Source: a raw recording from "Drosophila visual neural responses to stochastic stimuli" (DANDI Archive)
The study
The authors alter ion channel expression in single cell types of the fruit fly motion-detection circuit and ask how the timing of excitatory and inhibitory inputs sets speed tuning. Direction-selective T4 (light edges) and T5 (dark edges) cells compare signals from neighbouring points in space; T4 is excited by Mi1 and Tm3 and inhibited by Mi4 and CT1.

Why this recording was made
It is one of many recordings across manipulated and control flies, not chosen for what it shows. The optic lobe of a living female fly is imaged; T4 and T5 express GCaMP6f (brighter when calcium rises), and Mi4 carries RNAi against the calcium channel cacophony. Left panel: fluorescence, fixed contrast. Right panel: dF/F against each pixel's 25th percentile in this clip, black -95.2% to white +609.1%, dim pixels damped. The clip covers 0-59.69 s of a longer session: 195 frames, about 0.31 s apart, each averaging 4 raw frames (13 Hz stated; the series header says 3 Hz, taken to be an error). Visual stimuli were used, but what was shown and when is not stored. Stripes or uniform flicker are probably stray stimulus light. Frames appear already motion-corrected; 22 raw frames with large shifts were moved back, so jumps and black margins can occur. Bleaching is uncorrected. Smoothing 1 px; scale and orientation unknown.

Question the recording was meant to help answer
How do T4 and T5 cells respond to visual stimuli when this channel is targeted in Mi4?

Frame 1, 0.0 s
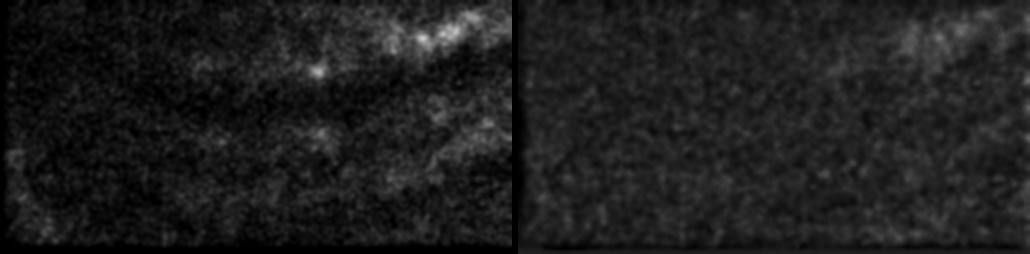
T4 and T5 neurons give the fly its first direction-selective motion signals, and GCaMP6f reports calcium in their processes here. T4 dendrites in the medulla handle moving light edges and T5 dendrites in the lobula handle dark ones; both send axons to the lobula plate, where four layers each represent one direction of motion. A T4 cell responds best when excitation from Mi1 and Tm3 and inhibition from Mi4 and CT1 arrive in the right order. Mi4 is unlabelled, so its effect can only be read through its targets. Cacophony is the main presynaptic calcium channel at fly synapses, so knocking it down should weaken Mi4's GABA release, probably altering T4's speed tuning or selectivity. T5 lacks major Mi4 input and should be less directly affected.

At the start, most of the T4/T5 processes sit near resting calcium: dF/F is close to baseline, and the close-up shows only noise-like grain. An upper band of labelled neuropil is separated by a darker gap from a lower one that is itself split into two strands, most clearly on the side of the activity. These are probably lobula plate layers, though the view cannot confirm this or separate T4 from T5. A stretch of the upper band is modestly above baseline, suggesting mild activity, either ongoing or driven by an unrecorded stimulus.

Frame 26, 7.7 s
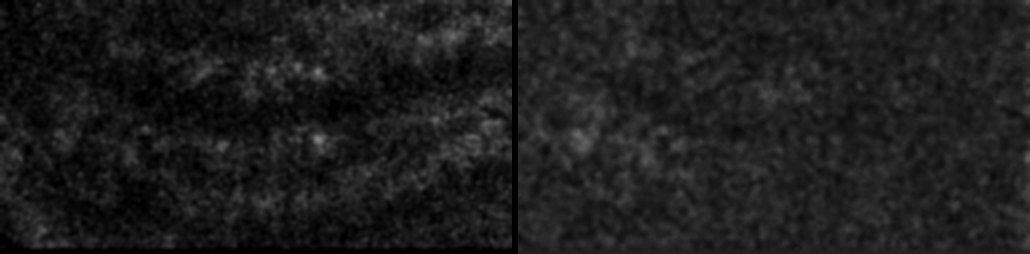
T4/T5 processes at one end of the bands signal in repeated bursts over these seconds, and then fall silent. In the upper band the raised stretch is brightest near 0.6 s, drops to less than half by about 3 s, brightens almost as strongly again at 4.9 s and reaches rest by about 6.2 s; the strands below it at the same end rise in the same bursts, more weakly. GCaMP6f signals usually fall within about a second of calcium returning to rest, so this pattern means renewed input rather than one slow decay.

At 3.4 s a compact spot midway along the upper band flashes strongly, and the middle-strand swelling directly beneath it rises weakly; both fade over the next two frames. Their alignment could mean a shared visual location, although this is unproven. Overall brightness stays constant throughout, so these events do not follow a general change in light and may be local or spontaneous.

At 7.7 s, a different set of processes, at the opposite end of the bands, rises weakly in both raw fluorescence and dF/F. Because T4/T5 terminals are retinotopic, this could be the start of a response at another point in visual space, but one weak frame cannot exclude tissue movement. Without stimulus timing, none of these changes can be attributed to Mi4 knockdown.

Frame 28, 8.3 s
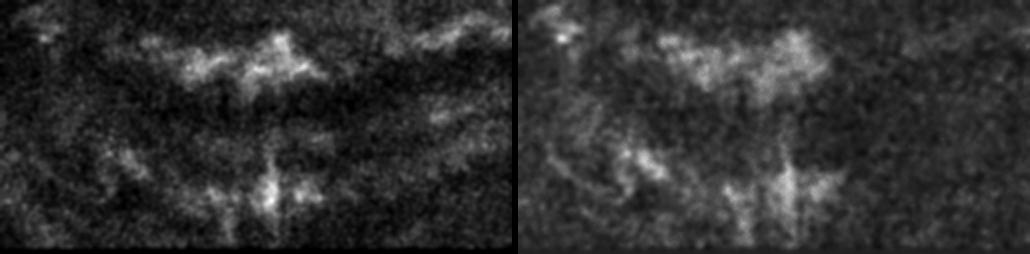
A patch of T4/T5 processes now fires a strong, fast calcium response: within about 0.6 s, GCaMP6f rises clearly in the upper band and in the lower processes. The weak rise at 7.7 s now looks like the leading edge of this response, since activity builds from that end. By 8.3 s those first processes have partly dimmed, while lower processes further along the tissue have become brightest. This order suggests an edge crossing visual space and recruiting retinotopic neighbours in turn. The background also begins to brighten, even where no process responds, as stray light from a display growing lighter would. If so, this is probably a light edge and T4 the main responder, but the stimulus is unrecorded and these few frames sample the sweep coarsely.

Thin neurites running across the bands also light up and are probably T4/T5 axons or their branches. The strand between the two active zones stays near baseline, as does most of the far half of the tissue in dF/F. Such layer-like selectivity would fit direction tuning. Some tissue movement is possible, but it would not easily produce this ordered spread. Nothing here isolates an effect of Mi4 knockdown.

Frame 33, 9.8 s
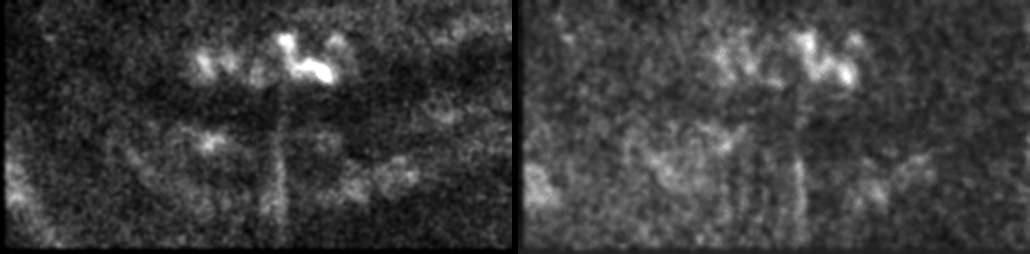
The T4/T5 response moves on rather than ending: over this second it leaves some processes and engages others further along. By 8.6 s calcium around the crossing neurite in the lower band falls to about half, yet in that same frame the brightest upper-band terminal begins its own steep rise. Drive therefore probably passed to neighbours instead of stopping, and a brief focus change may exaggerate the dip seen elsewhere. Upper-band activity then concentrates into compact varicosity-like spots further along, brightest at 9.5–9.8 s. The lower processes nearer the starting end dip and brighten again, peaking around 9.2 s, and those beyond the crossing neurite follow at about 9.5 s.

The middle strand, quiet earlier, now has one active spot, so it is responsive and was probably not driven by the first event. A different motion direction or edge polarity could explain this. The renewed activity near the start makes a single sweep too simple. The process in the lower corner climbs steadily from 8.6 to 9.8 s, so calcium entry explains its rise better than the tissue shift in the last frame. The background keeps brightening where nothing responds, so the diffuse part of the dF/F rise is probably added light. The effect of Mi4 knockdown cannot be isolated.

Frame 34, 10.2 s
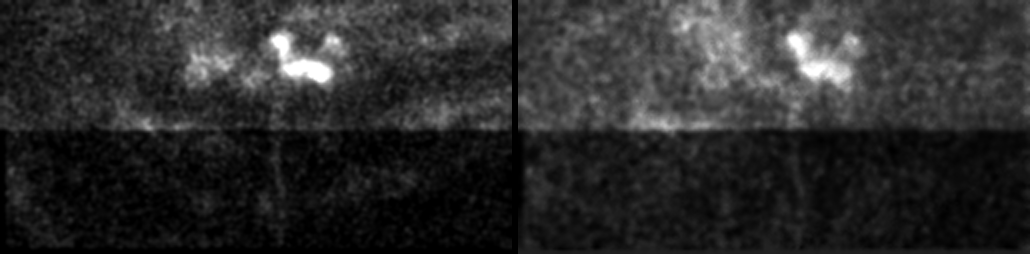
The compact varicosity-like processes of the upper band stay strongly active. At 10.2 s they are at least as bright as before in raw fluorescence and remain high in dF/F. Calcium there is thus sustained over several frames, probably because input is still driving these T4/T5 terminals. Meanwhile the neighbouring spots nearer the starting end dim in raw signal, and dF/F there turns more diffuse, so activity seems to be concentrating in this cluster. A patch of the middle strand near the starting end is also raised where it remains visible.

The sudden dimming of the lower processes is not a calcium event: it stops at a straight line across the whole field, cutting through strands, background and the crossing neurite alike. Only about a fifth of the signal remains below the line, as expected when most of the averaged raw frames lost this part during realignment after a large image shift. Whether the lower strands and most of the middle strand are still active cannot be judged here. The background above the line has been brightening since about 8 s even in unresponsive tissue, so part of the diffuse rise is probably stray light rather than calcium, though the localised spots remain convincing. Any Mi4 effect is still unresolved.

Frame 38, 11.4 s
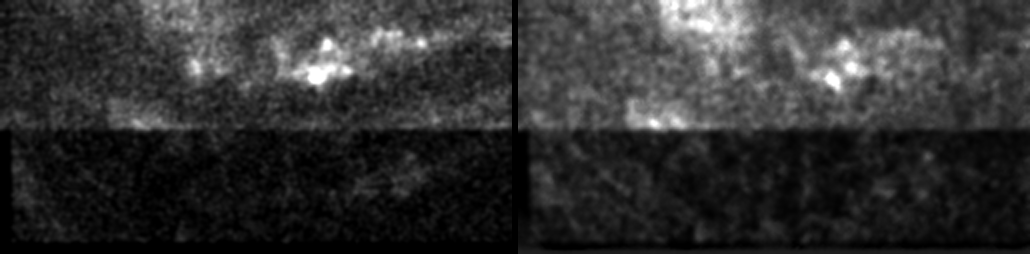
The active cluster in the upper band now hands over between neighbouring T4/T5 processes. Its arm nearest the starting end stays bright through 11.1 s, then calcium there collapses within a frame. The varicosities beyond its other end rise at 11.1 s, and by 11.4 s they and the adjoining stretch of the band have brightened clearly. The cluster's brightest terminal stays high throughout, so tissue shift alone is an unlikely cause. Excitation has probably moved to retinotopic neighbours, as slow motion would produce. The crossing neurite below that arm fades from about 11.1 s, hinting that the two belong to the same cell.

Nearer the starting end, a middle-strand patch active since 10.2 s and a group at the upper margin visible from 10.5 s remain active, so this is not a single sweep.

The lower strands are wholly black from 10.5 to 11.1 s and only partly restored at 11.4 s, so their data are missing rather than their calcium absent. Their activity is unknown, and no effect of Mi4 knockdown can be inferred.

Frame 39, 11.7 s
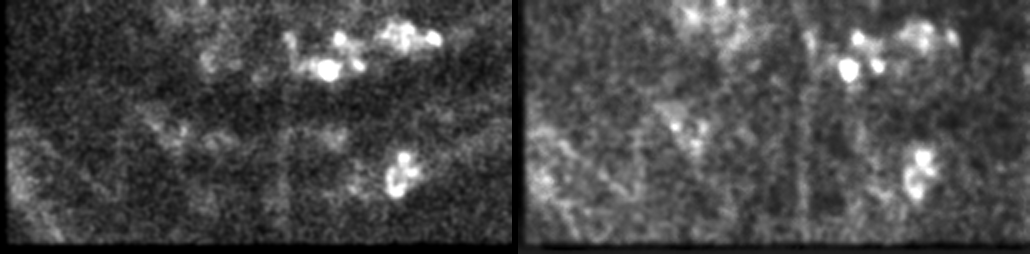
Activity among the T4/T5 processes keeps moving away from the starting end. In the upper band the varicosities beyond the cluster brighten clearly by 11.7 s, while the upper margin nearer the start dims and the middle-strand patch weakens to a few spots. The brightest terminals of the earlier cluster stay active, so recruitment overlaps with sustained calcium, as slow motion across neighbouring retinotopic inputs could produce. The tissue has shifted slightly, but that would not explain opposite changes at the two ends.

With the lower strands visible again, which supports missing data, a compact active cluster appears at about the same distance along them as the newly bright upper varicosities. Its two swellings, joined by a curved process, are probably terminals of one or a few cells. Faint spots in the same arrangement at 11.4 s suggest it was already active, so its onset is unknown. The two bands may share a visual location, but their alignment is unproven, and Mi4's contribution cannot be isolated.

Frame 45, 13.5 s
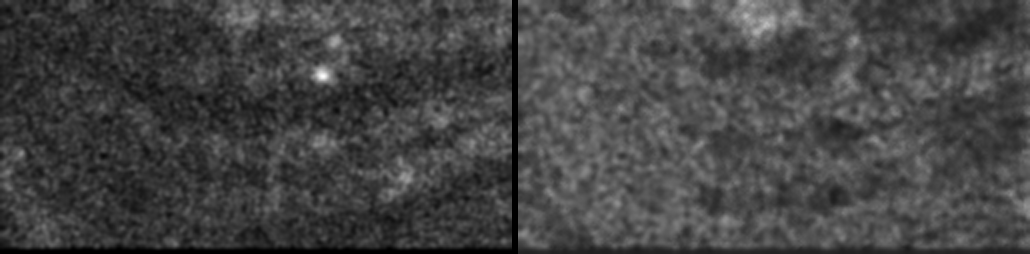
Most T4/T5 processes now return toward resting calcium, so the drive behind the previous phase has probably ended. The far upper-band varicosities and the paired swellings in the lower strand dim together, fall to roughly half or less of their 11.7 s level by 12.3 s and are close to rest by about 13 s, a speed that fits GCaMP6f decay once calcium entry stops.

The shutdown is not uniform: a compact group at the upper margin brightens at 12.3 s, peaks around 12.6 s and is down to about a third of that peak, but still raised, at 13.5 s, while middle-strand activity persists to about 12.6 s. These processes may prefer a different direction or edge polarity, or see another visual location. A slight tissue shift around 12.3 s could have brought some of the margin into view, but does not easily explain its later rise and fall.

One upper-band terminal also outlasts its neighbours: at 13.5 s it remains well above its resting fluorescence, so calcium there is still elevated. Its dF/F barely stands out only because the background has brightened to a similar relative level. That background rise is about equal in lit and unlit tissue, as stray light from a bright display would be, and it makes the naturally brighter bands look like troughs in dF/F although they too lie above baseline. The troughs are therefore not evidence of inhibition, and Mi4's effect remains unresolved.

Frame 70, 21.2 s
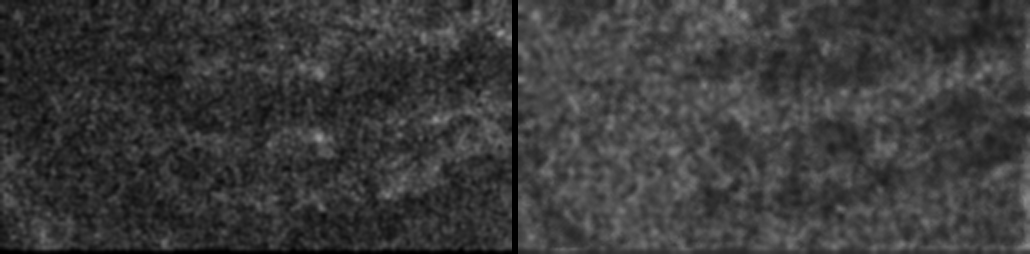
The T4/T5 population now settles to rest, with no ordered recruitment like that at 8–13 s. The bright upper-band terminal decays smoothly and is indistinguishable from rest by about 14.5 s, and the upper-margin group follows by 14.8 s, so the last processes to respond also shut down once input stops. Only weak, local rises follow: some far-end and lower-strand processes around 17.5–18.5 s and the upper-band terminal near 19.5 s, where small tissue shifts could contribute. Strong motion drive had probably stopped.

The background, by contrast, stays bright and steady from about 13 to 20.5 s and only begins to dim after that. Other flies in this dataset, including two controls, brighten over the same seconds, so this is probably light from the display rather than focus drift in this animal. The strong calcium therefore came while the light was increasing and ended once it was constant, which is what cells tuned to moving light edges should do; T4 is the likelier source. The lingering dF/F troughs along the bands arise because this added light raises the dim background proportionally more than the brighter neuropil. They are not inhibition, and rest alone cannot reveal how Mi4 knockdown alters motion responses.

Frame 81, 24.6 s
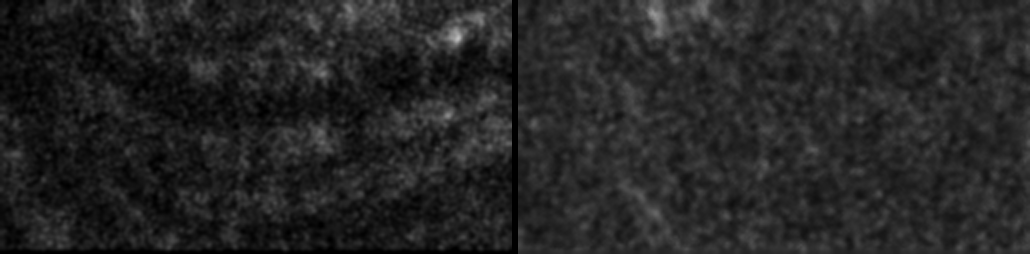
A few T4/T5 processes near the starting end become active again, but only weakly and locally. A compact patch there rises between 21.8 and 22.5 s, stays raised to about 23.1 s and is back near baseline by 23.4 s, a time course that fits a short calcium transient reported by GCaMP6f. A thin oblique process below it, probably a neurite, is also raised at 22.5 s, fades, and is clearest at 24.3 s together with separate spots at the upper margin a little further along. The bands beyond show no strong matching response by 24.6 s, so only a small retinotopic group was probably excited.

These events fall while the background light is dimming, from about 20.8 s onward. Darkening is the cue for T5 rather than T4, so a dark edge reaching one location after another could drive them, although polarity and direction are not recorded and ongoing activity cannot be excluded. The bands and the upper terminal stand out again, and the dF/F troughs disappear, because the added light recedes from bands and background alike. Neither the haze nor the troughs was a calcium signal. Mi4's effect remains unresolved.

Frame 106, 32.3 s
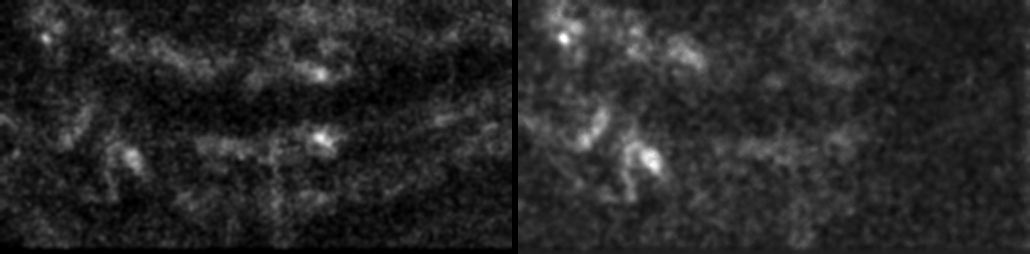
A large group of T4/T5 processes near the starting end now responds strongly. It begins at 32.0 s with one curved lower process and weaker upper-band patches at that end; by 32.3 s a bright upper spot and two groups of curved, swollen processes are strong there, and the upper-band cluster, middle strand and crossing neurite further along have started to rise. The far end stays near baseline. Nearby band landmarks stay in place, so tissue shift is an unlikely cause. The response enters at the same end as at 7.7–8.3 s and again spreads away from it, probably as an edge crosses the same visual location. The background starts to brighten with it, so a light edge acting on T4 is again likely, and part of the diffuse haze is probably stray light.

Before this, far-end processes are active at about 24.9–26.2 s, while the background light finishes dimming. They follow the weak starting-end and margin events of 22.5–24.3 s, so the weak activity may also have crossed the tissue in that order, as a dark edge driving T5 could produce. Faint local patches continue in the middle and lower strands through 28–29 s. Mi4's contribution remains unresolved.

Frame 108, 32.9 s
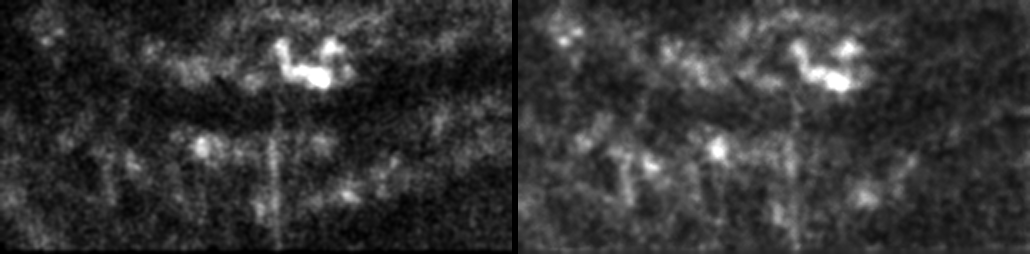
The T4/T5 response now spreads away from the starting end. Within 0.3 s the upper-band cluster rises strongly in both raw GCaMP6f and dF/F, with a compact focus in a lower strand at about the same distance along. By 32.9 s the cluster is stronger and its curved arm is filled, while the starting-end upper spot and paired lower swellings have dimmed but remain above baseline. This order suggests an edge reaching successive retinotopic inputs, much as at 8–10 s. The cluster becomes bright about 0.6 s after the first process responded, against 0.6–0.9 s in the first episode, but frames 0.3 s apart are too coarse to compare speeds.

The middle strand behaves differently: its swelling beneath the cluster leads at 32.3 s and then dims, while a varicosity nearer the starting end becomes its brightest point by 32.9 s, so activity there seems to run the opposite way. The crossing neurite brightens too and can now be followed faintly across the gap toward the arm, strengthening the idea that they belong to one cell. The same cluster responding twice argues for repeatable drive, but without controls or stimulus timing Mi4's effect remains unresolved.

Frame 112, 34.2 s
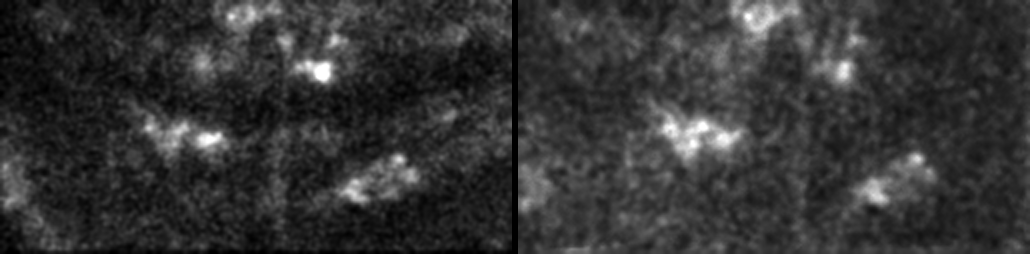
Activity among the T4/T5 processes now passes from the upper cluster to other strands. The cluster holds until about 33.5 s, then its curved arm fades by 34.2 s while its brightest terminal stays raised in dF/F. The crossing neurite fades alongside the arm, again fitting a shared cell.

Meanwhile the middle strand fills in from its single varicosity back toward the starting end, continuing its advance in the direction opposite to the upper band's. The same sequence occurred around 9.5–11 s, when this varicosity was active before the patch nearer the start. The paired swellings in the lower strand strengthen from 33.2 s and stay active, and the upper margin rises from 33.5 s. The middle strand and margin were also active together around 12.3–12.6 s, so they probably share a drive. Their reversed spread could reflect another motion direction or edge polarity, but the stimulus is unknown. Repeated recruitment indicates reliable input, without isolating Mi4's effect.

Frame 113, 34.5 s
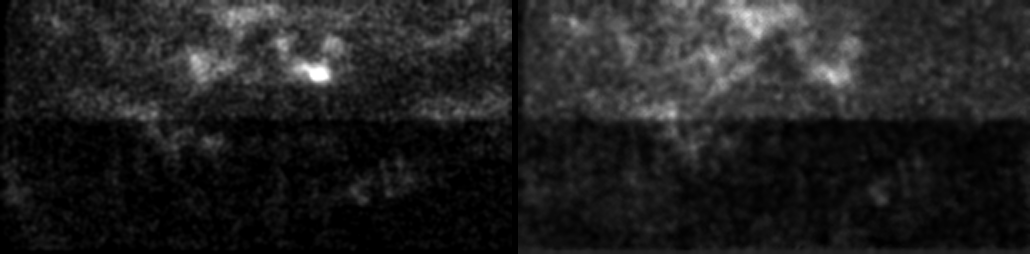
The upper T4/T5 processes stay active without clear new recruitment. The brightest terminal of the upper cluster holds most of its signal in raw GCaMP6f and dF/F. A neighbouring upper-band patch, on the side facing the middle strand, looks somewhat brighter, and the margin group, although broader in outline, is slightly weaker than at 34.2 s. Thin oblique streaks running toward the upper margin also stand out in dF/F, but the background has risen across the same region, so they cannot be taken as newly active processes from one frame. The phase that began at 33.2–33.5 s is probably continuing near its peak.

The abrupt fall in the middle and lower strands is not calcium leaving the cells, because it follows a straight line through tissue and background alike. The middle-strand portion above the line stays raised, and the paired swellings remain faintly visible below it, as if only some averaged raw frames contributed. Those processes were probably still active, but their calcium cannot be judged, and Mi4's effect remains unresolved.

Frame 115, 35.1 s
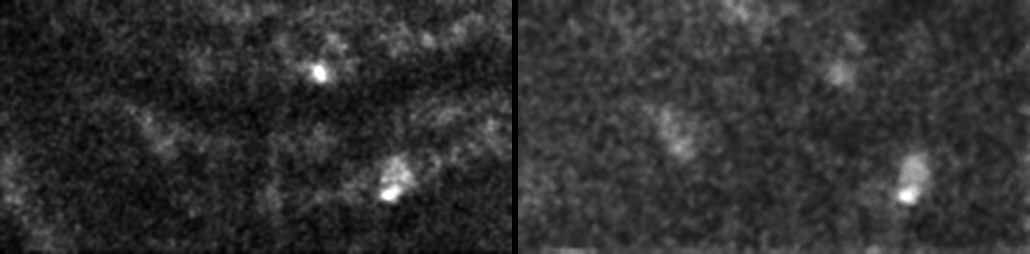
T4/T5 activity now narrows in the upper processes and concentrates in a compact lower-strand group. Of the paired swellings, one fades while the other and a spot at its edge brighten sharply between 34.8 and 35.1 s, in both raw GCaMP6f and dF/F. Part of the lower half is still missing from the 34.8 s average, which exaggerates the step, but the group ends well above its level before the loss. The upper terminal stays in place, so whole-field displacement is an unlikely cause. Excitation has probably passed between neighbouring terminals, much as in the upper cluster at 11.4 s. Nearby band structure sharpens without matching dF/F, so a focus change may also contribute.

The upper margin and the patch facing the middle strand decline, and the upper terminal's dF/F weakens though it stays bright in raw signal. The middle strand remains active on both sides of the former boundary, so its fall at 34.5 s was indeed missing signal. The oblique streaks of the previous frame vanish. Mi4's contribution remains unresolved.

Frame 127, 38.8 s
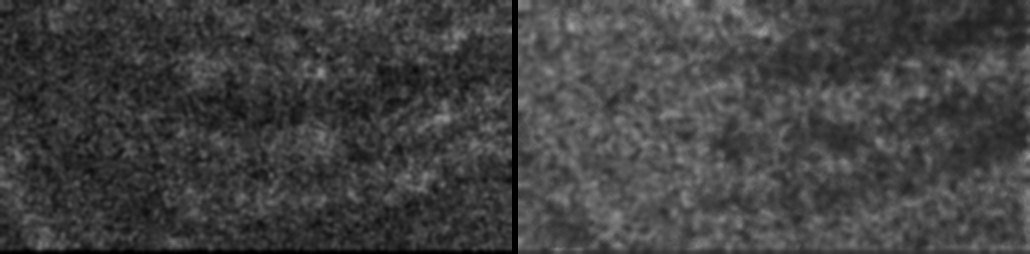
The T4/T5 processes shut down in sequence, ending the response phase that began at 32 s. The middle strand is at rest by 35.7 s, while the compact lower-strand group stays strongly active as a bright spot and an adjoining elongated process. The varicosities beyond the upper cluster also rise modestly, peaking at about 35.7 s; they and the lower-strand group followed the cluster in the first episode too. The lower-strand group is only faintly raised by 36.3 s and nearly gone by 36.9 s, a decline compatible with GCaMP6f decay after input stops. The upper terminal weakens at 36.0 s, recovers partly around 36.6 s and reaches rest only by 38.8 s, so its calcium again outlasts most of its neighbours. The last processes were probably those whose inputs were driven latest. Both strong episodes last roughly 5–6 s, perhaps reflecting a repeated stimulus.

From about 36 s the background brightens again and is steady by 38 s, in unresponsive tissue as much as near the bands. This repeats the rise of 8–13 s and is probably light from the display. Band signal does not fall below baseline; it merely gains proportionally less than the dim background, which makes the bands look like dF/F troughs and the terminal lose contrast. The troughs are not evidence of inhibition, and Mi4's effect remains unresolved.

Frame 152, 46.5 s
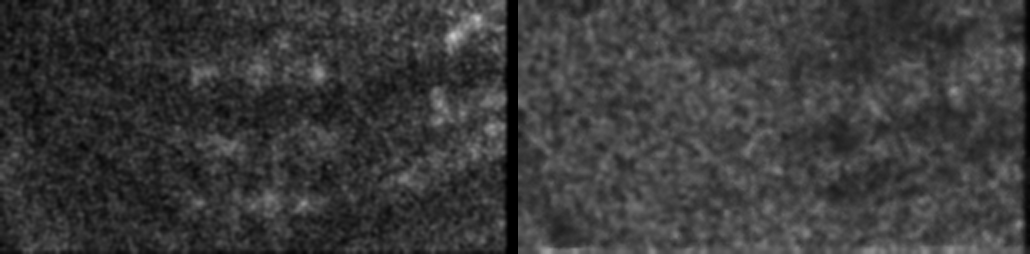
Most T4/T5 processes stay near rest, but a strong, brief calcium event interrupts the quiet at the far end of the bands. The upper band and the strands below begin to rise there at 42.5 s, reach about 200–250% dF/F at 42.8 s, are still bright at 43.1 s and are nearly at rest by 43.4 s. The rest of the tissue stays flat and in register, and the active spots lie along the bands' existing structure, so a short burst in a group of retinotopic neighbours is more likely than displacement, although a local shift at the edge of the field cannot be excluded. The background light is steady at that moment, so this event was not driven by the overall brightening and may be spontaneous or local.

The far-end processes are only weakly raised again at 46.5 s, when rows of varicosity-like spots stand out, including the upper terminal. The background light has been dimming since about 43.5 s, which lifts the contrast of resting GCaMP6f and softens the dF/F troughs, so most of this sharpening is optical. The widened black margin at 46.5 s shows that this frame was also realigned sideways. Mi4's effect cannot be read from this interval.

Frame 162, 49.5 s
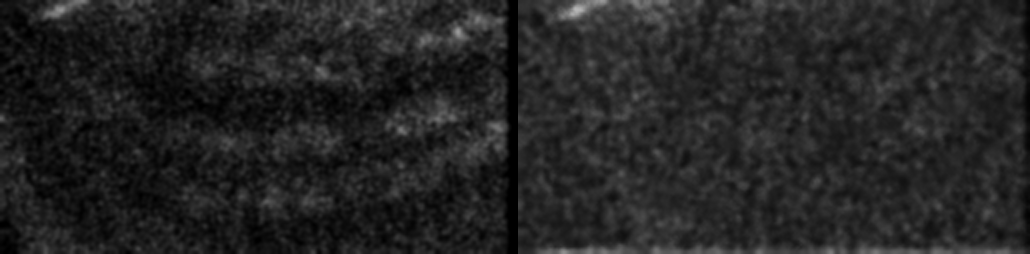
Some T4/T5 processes leave rest again, in a weaker and more local response than the strong episodes. In the upper band, varicosities toward the end opposite the black margin rise faintly from about 46.8 s and are clearer in raw GCaMP6f by 47.7–48.0 s. Calcium then concentrates at the outer tip of that group, peaking around 48.6 s in dF/F, and is nearly gone from there by 49.5 s. At 49.2–49.5 s an elongated process further out at the upper margin becomes visible and then strong. This outward order could be a moving edge reaching successive retinotopic inputs, but displacement could have helped bring the last process into view.

The background light is dimming throughout, as it was during the weak events of 22–26 s, so a dark edge acting on T5 is a plausible drive. Then the start of the sequence lay nearest the starting end; now activity travels toward that end, as another direction of motion could produce.

A thin oblique neurite below the tip peaks at 48.6 s and fades along with it. A faint trace toward the tip suggests they belong to the same cells, with calcium entering both axon and terminals. Other strands show no matching strong rise, so drive was probably local. Mi4's effect remains unresolved.

